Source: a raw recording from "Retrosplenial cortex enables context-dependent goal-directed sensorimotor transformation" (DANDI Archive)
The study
Thirsty head-fixed mice lick for water after a brief whisker deflection, rewarded under only one of two alternating background noises; licking after a tone is always rewarded. The authors ask how context changes the flow of cortical activity from sensation to movement, using widefield imaging and local laser inhibition.

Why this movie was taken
It is one of many sessions, a calcium-insensitive control with a blue laser (probably no ChR2). The marker is tdTomato (line inferred; the file says jRGECO1a), so changes reflect blood, movement or stray light, not calcium. One panel shows dF/F of the left dorsal cortex through the skull, black -2.1% to white +6.5%, without haemodynamic correction. Anterior is right, lateral up, midline along the bottom; the top right corner is outside the brain. Pixels are 27.8 µm, enlarged 2x; single cells are not resolved. Four 5 s trials are joined without pauses, 0.1 s per frame (5 raw frames averaged). Brown noise, whisker rewarded. Whisker 1.0 s, lick ~1.7 s, water; tone 6.0 s, lick ~6.5 s, water; no stimulus or lick response at 11.0 and 16.0 s. Laser for 1 s from 1.0 and 11.0 s (control site off the left edge), 6.0 s (x 83%, y 74%) and 16.0 s (x 27%, y 17%).

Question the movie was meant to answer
Without a calcium sensor, does the signal change around stimuli, licking or laser light, and if so where and when?

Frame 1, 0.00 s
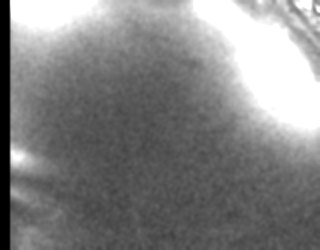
The left dorsal cortex is viewed through the skull of a thirsty mouse, from posterior sensory areas to frontal motor areas. In such mice, a whisker deflection normally excites whisker somatosensory cortex, and activity then spreads to frontal and tongue/jaw motor regions before licking; background noise tells the animal whether that lick will pay. Active neurons also drive local arteriole dilation, usually over a second or more, and the extra haemoglobin absorbs excitation and emitted light. Because tdTomato does not bind calcium, spiking cannot brighten it directly. This control therefore isolates what blood, movement and stray light contribute around whisker or tone, licking and laser.

The mouse is now one second before the whisker stimulus, in the rewarded context, with the laser off. Central and medial cortex is fairly even, about 0.7% above zero, with no focus over the expected whisker or motor areas. The anterolateral margin and posterolateral corner exceed the top of the scale, and small streaks mark the posterior edge. Zero here is each point's own low level, the value it falls below in only a quarter of these trials. A bright edge at rest therefore need not have brightened; it may be an edge that is much darker at other times. Its smooth spread toward non-brain surroundings suggests that stray light or dim fluorescence exaggerates its changes.

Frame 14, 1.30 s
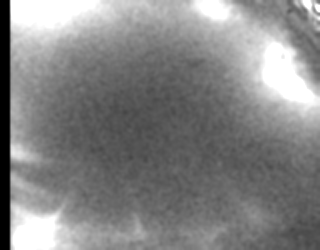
The mouse has received the whisker deflection, and probably its body or face is now moving ahead of the lick at about 1.7 s. Whisker stimulus and laser begin at 1.0 s. At 1.10 s the posteromedial corner is only slightly brighter, within its pre-stimulus range; by 1.20 s it has gained nearly 4% more, and in the same 0.1 s the bright anterolateral margin shrinks to less than a third of its area. By 1.30 s the corner exceeds the scale and faint streaks appear along the midline.

Opposite changes at distant edges in one 0.1 s step are too fast for arteriole dilation. The streaks are single bright lines without a dark twin, which a sideways shift of a vessel should leave. Extra light over dim vessels, or a slight focus change as the brain moves, fits better. The main step comes 0.1–0.2 s after laser onset, which argues against laser light alone, although the laser site lies beyond the posterior edge, so some contribution remains possible.

Whisker cortex shows no distinct focus and changes by only about 0.3%, as expected without a calcium sensor. The posteromedial corner had also fallen by about 3% between 0.5 and 0.7 s, before any stimulus, so spontaneous movement or light changes form part of this background.

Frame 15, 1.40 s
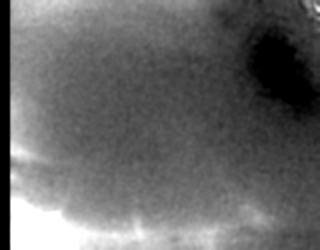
The mouse is still about 0.3 s from its detected lick, yet the apparent signal at the edges of its cortex is changing violently, probably because the head, face or body is already moving. The anterolateral margin flips from above the scale to below it, a fall of more than 8.6% within 0.1 s. The posterolateral corner fades too, while the posteromedial increase spreads forward along the midline. Arterioles cannot dilate and refill that fast, and tdTomato does not report spiking.

This lateral loss with medial gain suggests a slight tilt or shift of the brain, or a redistribution of stray light. Most of the core that was above the scale is now below it, in place. A dimly fluorescent margin would exaggerate change in either direction, so this flip does not decide between moving tissue and changed light. The laser began 0.4 s earlier, so its onset does not explain this step.

Central cortex stays nearly constant. With a calcium sensor, these margins could be misread as frontal suppression and medial activation before licking.

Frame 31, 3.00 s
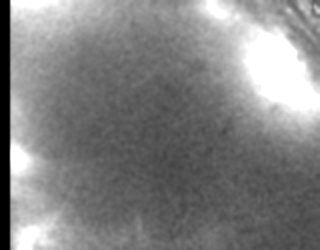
The mouse makes its detected lick at about 1.7 s and receives water, and its cortex then shows repeated optical swings, probably as tongue, jaw and body movements load the fixed head. In other head-fixed mice, chewing and licking are among the strongest drivers of brain movement (PMC12119086). From 1.60 to 1.70 s the dimming covers much of frontal and lateral cortex, while the midline stays high. The anterolateral core recovers at 1.90 s, falls again from 2.00 to 2.30 s, rebounds by 2.50 s, weakens at 2.70 s and exceeds the scale at 3.00 s. Lateral and midline cortex again tend to change oppositely.

Reversals within 0.2–0.3 s are too fast for blood volume, although a slower vascular response may lie beneath them. The laser ended at 2.0 s, yet the lateral dimming at 2.20 s and the later swings persist without it. By 3.00 s the lateral edge is bright again, as before the stimulus, but recovery is incomplete medially: the posteromedial corner stays several per cent above its pre-stimulus level and the midline remains slightly raised. A changed posture probably outlasts the quicker facial movement. The artefact is therefore not confined to the margins: around licking it could mimic broad frontal suppression.

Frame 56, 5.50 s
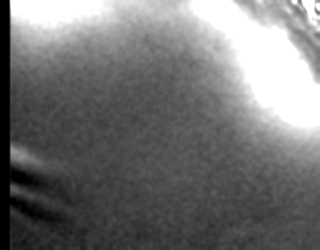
The mouse is now past its first rewarded lick. By 3.40 s paired dark bands replace the brightness at the posterior edge of its cortex, and they hold nearly the same position from 3.80 to 4.70 s. This fits a held posture better than rhythmic tongue movement, with a vessel or other sharp edge displaced or shadowed. A quick swing interrupts it at 3.60 s, when the anterolateral margin drops back into the scale and the posteromedial corner brightens.

Most of the cortex, including its centre, also dims diffusely by about 1% between 3.20 and 3.80 s, then recovers fully by 4.70 s. About two seconds after licking, that slower, broader change could include arteriole dilation, with haemoglobin absorbing tdTomato light; brief body movements alone can raise cortical blood volume in awake mice (PMC8802326). However, the bands darken and the anterolateral margin changes at the same time, so movement or stray light remains a strong alternative.

The step between 4.70 and 5.10 s crosses into a new trial, so it is not a continuous response. Within that trial, before the tone and with the laser off, the bands reappear between 5.10 and 5.50 s. Neither sensory stimulus nor laser is needed for them, and spontaneous movement is the likeliest cause.

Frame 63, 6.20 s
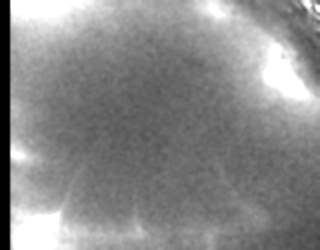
The mouse has just heard the tone and is probably making a fast orienting or postural movement, about 0.3 s before its detected lick. Before the tone, the dark bands at the posterior edge of its cortex deepen at 5.60 s, then fade gradually through 6.00 s, as if a spontaneous movement were relaxing.

The abrupt step comes between 6.00 and 6.10 s: posterior and posteromedial cortex rises above the scale, midline vessel-like streaks sharpen, and in that same step the anterolateral bright margin shrinks to a small core, so gain and loss start together. By 6.20 s the posterior edge partly recedes while the posteromedial corner stays high. Blood volume cannot change this fast. In other head-fixed mice, sounds can evoke startle-like movements within 50 ms (PMC9905016), so a movement at this latency is plausible.

This resembles the pattern after the whisker deflection, so it is not specific to touch. Laser onset coincides with the tone, so timing cannot separate them. However, the laser now targets frontal cortex beside anterolateral motor cortex, where no focus appears, and the largest changes lie far away. Direct laser light is therefore a poor explanation, though scattered light or a reaction to the flash remains possible.

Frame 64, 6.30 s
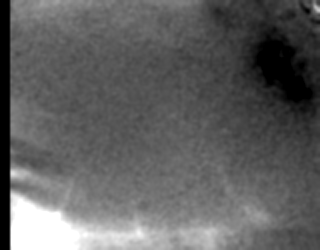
The mouse is probably already moving its face, jaw or body about 0.2 s before its detected lick, and its cortex repeats the optical reversal that preceded the whisker-trial lick. The remaining anterolateral core falls from above the scale to below it within 0.1 s, a drop of more than 8.6%, while lateral and posterolateral cortex dim. The posteromedial increase extends forward along the midline, beside renewed bands at the posterior edge.

Neither spiking nor blood volume can explain this step in tdTomato. Its recurrence after touch and sound, with different laser sites, favours a shared movement that tilts the brain or redirects stray light. A faint medial frontal patch lies near the laser site but was already present at 6.20 s and is offset toward the midline, so it is weak evidence for laser light. Since both lasers began with the stimuli, a startle to the flash remains possible; laser trials without stimulus or lick would test this.

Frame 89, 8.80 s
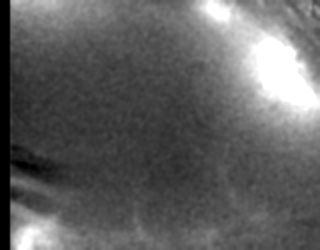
The mouse licks at about 6.5 s and receives water, and its cortex then swings repeatedly. The anterolateral margin rebounds at 6.70–6.80 s, drops below the scale from 6.90 to 7.10 s, exceeds it again at 7.30 s, drops at 7.50–7.70 s, and falls again at 8.10–8.20 and 8.50 s with much of lateral cortex. Posteromedial cortex generally brightens as the margin falls. The laser ended at 7.0 s, so direct light cannot drive the later swings. Licking or postural movement remains likelier; mice usually lick at 4–9 Hz (PMC11870073), too fast for this sampling to follow faithfully, so the 0.3–0.6 s spacing may not be the lick rhythm.

The midline increase recedes in steps rather than smoothly, rising again near 7.60 and 8.10 s. Under these swings central cortex loses about 1.7%, from nearly 0.9% at 7.40 s to about -0.9% at 8.50 s. Such a delay of about 2 s after licking, as in the whisker trial, could reflect arteriole dilation, with haemoglobin absorbing tdTomato light. But about 1% of that loss comes between 7.50 and 7.80 s, and 0.7% returns between 8.50 and 8.80 s as the margin rebounds, so fast light changes contribute. Any vascular part is uncertain, and the posterior bands' return suggests posture is changing too.

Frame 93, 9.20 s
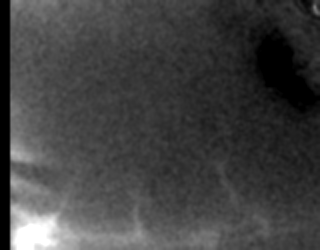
The mouse is probably still moving its jaw, tongue or body, about 2.7 s after its detected lick and 2.2 s after the laser ended. The anterolateral margin of its cortex shrinks, regrows and shrinks again from 8.80 to 9.10 s, then flips below the scale by 9.20 s. That alternation could reflect continued licking, which in mice typically runs at several cycles per second, but 0.1 s sampling is too coarse to establish its rhythm.

During the flip the posteromedial corner expands, the posterior bands lighten and the posterolateral corner fades, the same lateral loss and medial gain seen before both licks. The reversal therefore needs neither a new stimulus nor laser onset, which weakens startle to the flash as a general explanation, though not for the earlier trial-onset steps.

Central cortex stays slightly below zero and almost constant through this swing. The remaining dimness is compatible with raised blood volume, but part of the earlier dip had just reversed within 0.3 s, so slow postural drift or changed light explains it equally well.

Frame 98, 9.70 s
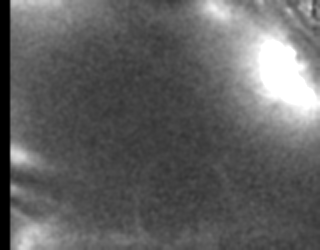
The mouse is probably still moving its jaw, tongue or face, about 3 s after its detected lick and with neither stimulus nor laser present. The anterolateral margin of its cortex returns to baseline by 9.30 s, stays flat at 9.40 s, dips below the scale in a smaller core at 9.50 s, then climbs past the top by 9.70 s, a swing of more than 8.6% in 0.2 s. Two dips 0.3 s apart could reflect rhythmic licking, but undersampling could disguise faster cycles.

The posteromedial corner stays high through most of these swings and fades clearly only by 9.70 s. The two edges are therefore less tightly coupled than a single seesaw tilt implies. Probably a sustained displacement or posture acts medially, while quicker facial movement changes stray light laterally.

Central cortex remains near baseline, at most slightly brighter by 9.70 s as the margin's glow spreads. Its slower dimming has not clearly reversed, which remains compatible with raised blood volume.

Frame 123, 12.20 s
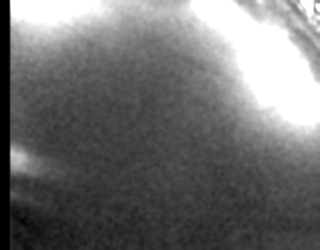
The mouse has entered a new trial with no whisker or tone and no detected lick, and its cortex largely holds its pre-stimulus optical state. From 10.10 s the anterolateral margin and posterolateral corner stay above the scale, as at 0.00 s; the step from 9.70 s crosses the trial join, so it is not a response. The laser runs from 11.0 to 12.0 s at the control site used in the whisker trial, yet no lateral loss with medial gain appears at any time in it. This weakens both direct laser light and startle to the flash, and favours movement as the cause of the earlier reversals.

Medial and central cortex does fluctuate. It drops within 0.2 s at 10.20–10.30 s, before the laser, recovers by 11.10 s, then drops again at 11.50 s, half a second into the laser, and is lowest at 11.70 s before partly recovering by 12.20 s. Both drops begin with a sudden darkening of the posterior bands, which points to small movements rather than blood volume. At the lowest point, midline vessels that looked bright in the earlier reversals look dark, so the same fixed lines change sign with the light reaching medial cortex. These swings do not track laser onset, though a laser contribution to the deeper dip cannot be excluded.

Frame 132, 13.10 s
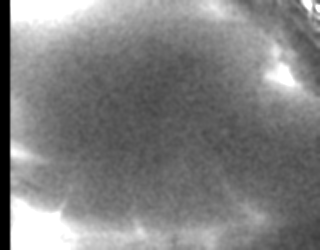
The mouse probably begins a spontaneous movement here, with no whisker or tone stimulus and the laser off since 12.0 s. Until 12.70 s its cortex stays quiet. Medial regions make only a small second dip at 12.40 s, shallower than the one during the laser, so recovery after the laser neither proves nor excludes a laser contribution.

Between 12.70 and 12.80 s medial and central cortex brightens broadly, and in the same 0.1 s the anterolateral bright margin loses about a third of its area. By 13.00 s the posteromedial corner exceeds the scale, midline vessel-like streaks sharpen and the posterior bands shift, while the margin shrinks to a small core that contracts further by 13.10 s. The vessels appear as single bright lines that stay in place, which suggests added light or changed focus more than sideways displacement; blood volume is too slow.

This repeats the start of the pre-lick pattern without a stimulus, so movement of other kinds can produce it. No lick response was detected, but a late lick outside the response window remains possible.

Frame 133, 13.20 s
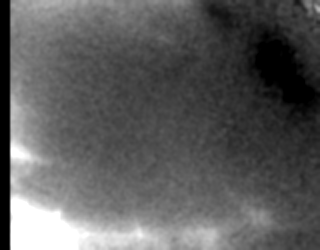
The mouse is probably carrying a spontaneous face, jaw or body movement through to its fast phase, because its cortex now completes the same optical reversal that preceded both detected licks. The anterolateral margin drops from above the scale to below it within 0.1 s, and the dark patch extends well beyond the bright core that remained at 13.10 s. The posterolateral corner fades and frontal and lateral cortex dims, while the posteromedial corner stays high. Blood volume cannot fall or rise this fast, and tdTomato does not report spiking.

The laser ended 1.2 s ago and no whisker or tone stimulus was given, so neither is needed for the full reversal. As before both licks, lateral loss and medial gain begin together; the margin only seems to flip later because it starts above the scale. A sharp second stage then takes it below, consistent with a first postural change followed by a quicker facial movement. An undetected or late lick could still be the cause. Absence of a lick response therefore does not guarantee an artefact-free trial.

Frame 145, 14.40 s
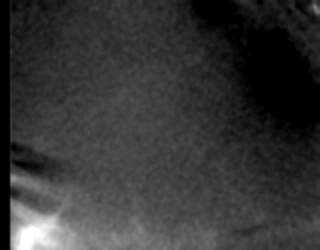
The mouse probably continues a vigorous spontaneous movement, because its cortex shows a broad, sustained optical loss without a sensory stimulus, a laser or a detected lick response. By 13.40 s frontal and lateral cortex falls to or below the bottom of the scale, and much of it stays there through 13.90 s. This hold suggests a maintained face or body posture, or repeated movements, better than one brief lick. A late lick bout remains possible.

Recovery is uneven. Frontal cortex partly returns by 14.00 s while posterolateral cortex stays dark; at 14.20 s posterolateral cortex is only partly back and dims again at 14.30 s, while the anterolateral margin drops afresh and widens by 14.40 s. The posteromedial increase fades through 14.10 s and rebounds at 14.20 s, as fine vessel-like lines sharpen and the posterior bands return. Several displacements or light paths probably combine, so a single tilt is too simple.

Central cortex brightens by about 0.8% within 0.1 s, then dims again by 14.40 s. Its dimness here therefore cannot be read as arteriole dilation alone, which makes me less confident in that reading after the two licks.

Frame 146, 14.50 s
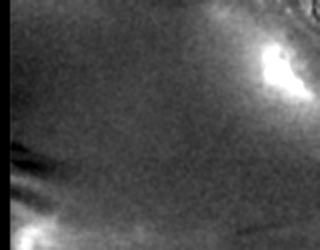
The mouse probably snaps its face or jaw back, or begins the next stroke of a repeated movement. The anterolateral margin of its cortex jumps from below the scale to above it, a rise of more than 8.6% in 0.1 s. Earlier falls at this margin were just as abrupt, and such fast change in both directions suits moving tissue or redirected light. Blood volume could not reverse so quickly, and tdTomato cannot report a burst of spiking. The laser has been off for 2.5 s, and no whisker or tone stimulus was given.

The posteromedial corner and medial strip weaken, so lateral gain again accompanies medial loss. However, the posterior bands and a fine vessel-like line near the anterior midline barely move. A held posture probably maintains these, while a quicker facial movement changes light laterally. Central cortex stays near baseline, slightly dimmer at most. With a calcium sensor, this glow could pass for frontal activation.

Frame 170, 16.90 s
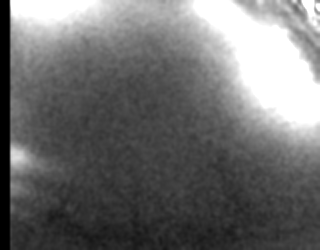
The mouse's spontaneous movement is probably easing by 14.90 s. The anterolateral margin and much of the posterolateral corner are again above the scale, while the posterior bands and posteromedial glow persist, so lateral light recovers before whatever holds the medial pattern. The next change crosses into a new trial and is not a response.

In that trial, with no whisker, tone or detected lick, the laser runs from 16.0 s over posterolateral cortex. The whole cortex brightens by about 0.5% in the laser's first 0.1 s, but without a focus at the target, and steps this large also occur without laser; no such step accompanied the previous lick-free laser. No full lateral loss with medial gain occurs. At 16.70 s, however, a weak version appears: posterior and medial cortex gains 1–3% as the anterolateral margin narrows, then most of it reverses by 16.90 s. A small movement is its likeliest source, late in the laser rather than at its onset.

Medial cortex is darkest at 15.10–15.30 s, before the laser, recovers by 16.00 s, dims at 16.50 s and, after the brief gain, is dim again at 16.90 s. The last fall takes only 0.1 s and spans the centre, so movement or changed light is likelier than blood.

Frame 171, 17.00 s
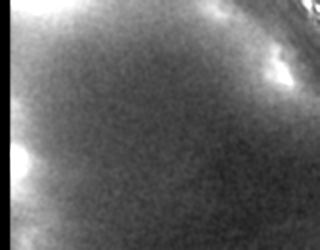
The mouse probably begins another spontaneous movement, because its cortex repeats the opening step of the earlier reversals with no whisker or tone stimulus and no detected lick. Within 0.1 s most of the anterolateral margin falls back into the scale, leaving a small core above it, while the posterior spot expands past the top and posteromedial cortex brightens. Medial frontal cortex stays dark, so the medial gain is confined to the posterior end. Blood volume is too slow, and tdTomato does not report spiking; slight brain displacement or redirected light remains likelier.

The laser ends at this moment, so loss of its light or a reaction to its switching off cannot be excluded. However, its posterolateral target shows no focal drop, and a similar step came about a second after the previous laser ended, whereas that offset itself produced no such pattern by 12.20 s. The different laser site limits this comparison.

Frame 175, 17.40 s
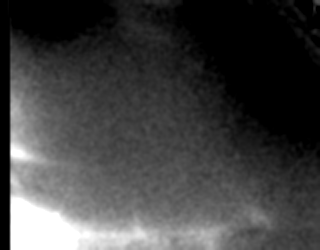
The mouse is probably making another vigorous spontaneous movement, because its cortex completes the full reversal without a whisker or tone stimulus or a detected lick response. The anterolateral margin first rebounds strongly at 17.10 s, so its drop at 17.00 s was a brief swing rather than a steady opening step. The margin falls back into the scale by 17.20 s as the posteromedial corner exceeds it and midline vessel-like lines sharpen. It flips below the scale at 17.30 s, and by 17.40 s the loss spans much of frontal and lateral cortex and the posterolateral corner.

Medial gain and lateral loss again begin together, at 17.00 s, and only the second, larger lateral fall comes later. The medial gain meanwhile persists through the lateral rebound and extends toward frontal cortex, which suggests a held posture medially and quicker light changes laterally. Blood volume cannot change this fast. The posterolateral loss borders the laser target, but that corner was still bright at 17.10 and 17.20 s, after the laser ended, so simple loss of laser light does not explain it. A reaction to laser offset, or a late lick, remains possible.

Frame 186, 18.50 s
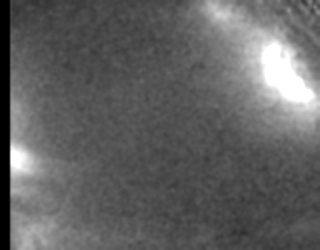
The mouse probably holds a face or body movement for about a second and then releases it, with no whisker or tone stimulus, no detected lick response and the laser off since 17.0 s. Loss across its lateral and frontal cortex widens by 17.60 s and holds through 17.80 s, much like the sustained loss after 13.2 s, so a maintained posture or repeated strokes fit better than one brief lick. A late lick bout remains possible.

Release is uneven. From 17.90 to 18.10 s the dark region shrinks while the posteromedial excess subsides, so lateral and medial signals ease together; the lateral loss then widens again at 18.20 s, and medial signal partly rebounds at 18.30 s. Between 18.30 and 18.50 s the anterolateral core jumps from near the bottom of the scale to above the top, too fast for blood volume, while the posterolateral corner only partly recovers. Neither edge therefore leads consistently, unlike the lateral-first recovery at 14.90 s.

Central cortex changes by only about half a per cent, so no clear vascular response emerges beneath the artefact.

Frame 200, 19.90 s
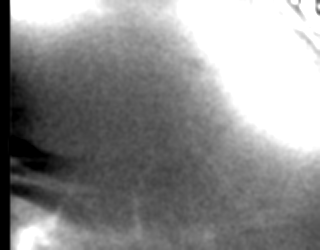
The mouse is probably still moving or settling its face and body, nearly 3 s after the laser ended, and its cortex ends with the widest anterolateral brightening so far. That margin's core falls to a thin dark rim at 18.70 s, exceeds the scale by 18.80 s and widens through 19.10 s, then drops sharply to leave a dark rim again at 19.30 s. It is back above the scale at 19.40 s, spreads across lateral frontal cortex by 19.70 s and holds at 19.90 s. The excess also floods the non-brain corner, strong evidence for stray light rather than cortical activity or blood volume.

The posterior bands return by 18.60 s, weaken abruptly at 19.20 s and deepen again by 19.50 s, suggesting repeated displacement or shadowing. The posteromedial corner, briefly low at 18.60 s, rises at both dark-rim moments, yet it stays high while lateral light surges at the end, so opposite lateral and medial changes are common but not obligatory.

Central cortex loses about 1% between 18.70 and 19.40 s, then recovers almost fully by 19.90 s. Coming about 2 s after the spontaneous movement began, this could include delayed arteriole dilation, but the concurrent artefact prevents a firm assignment.

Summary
In a thirsty mouse, a whisker deflection or tone is normally turned into licking through sensory, frontal and tongue/jaw motor cortex. tdTomato cannot report that spiking, so this movie shows blood, movement and stray light. At quiet times (0.0–1.1, 5.0–6.0, 10.0–12.7 s) the anterolateral and posterolateral margins sit above the scale. That is their resting state: zero is each point's low quartile, which these edges reach mainly during movement. After whisker (from about 1.2 s) and tone (6.1 s), the posteromedial corner brightens as the anterolateral margin shrinks, and the margin then flips below the scale at 1.40 and 6.30 s, before licks at about 1.7 and 6.5 s. Swings continue for seconds after licking, including falls near 6.9, 7.6, 8.1, 8.5 and 9.2 s. Similar reversals begin at 12.8–13.2 s and 17.0–17.4 s without stimulus or detected lick, and frontal and lateral loss is then sustained. Changes of more than 8.6% in 0.1 s are too fast for blood volume. Body or facial movement that redirects light, moves the brain or changes focus is the likeliest cause. Slower central dimming, possibly vascular, followed both licks by about 2 s but was mixed with fast artefact.

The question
Yes, the signal changes strongly without a calcium sensor, mainly at the anterolateral, posterolateral and posteromedial edges, and spreads across frontal and lateral cortex around licking. The steps at 1.20–1.40 and 6.10–6.30 s precede detected licks. Those at 13.20 and 17.30–17.40 s show that neither stimulus nor detected lick is required. Laser light produces no clear focal change: the full reversal is absent throughout 11.0–12.0 and 16.0–16.9 s, and no focus appears at the frontal or posterolateral targets. A field-wide rise of about 0.5% at 16.0 s coincides with laser onset, but equal steps occur without laser. In another session of this mouse recorded without laser or lick responses, lateral drops recur, so laser light is not needed. The answer is clear that artefact exists and where, but only partial on cause. Stimulus and laser start together in the response trials, behaviour is not filmed, and there are four trials with no haemodynamic correction.

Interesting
First, posteromedial gain and anterolateral loss start in the same 0.1 s step, within 0.2 s of the tone and slightly later after the whisker; the margin only appears to follow because it begins above the scale. A second, larger lateral fall comes 0.2–0.4 s later. A postural adjustment followed by jaw movement could give two stages. Sounds can evoke startle-like movements within 50 ms in head-fixed mice (PMC9905016), and licking strongly moves the brain (PMC12119086). I am confident in the timing, not the cause. Face and paw video and laser-free tone trials would test it.

Second, midline vessels appear as single bright lines during reversals and as dark lines during medial dips such as 11.7 s, without the paired bright and dark edges that sideways shift should leave. Added or removed light over dim vessels, or focus change, explains this better than lateral displacement. Confidence is moderate; a structural image tracked frame by frame would test it. Both trials without a detected lick also contain reversals that begin 0.8 s after laser offset or at it; the second follows a weak precursor at 16.7 s. Late licks, spontaneous movement or reactions to offset could explain them, and lick-sensor traces would help.

Third, central cortex dips about 2 s after both licks, and modestly after the movement near 17 s. In another session of this mouse it also dips 1.6–1.7 s after unrewarded licks, so water is not required. This may be arteriole dilation driven by movement, but part of the dip after the second lick reverses within 0.3 s, so confidence is low. Reflectance imaging at two wavelengths with motion registration could separate blood from displacement.

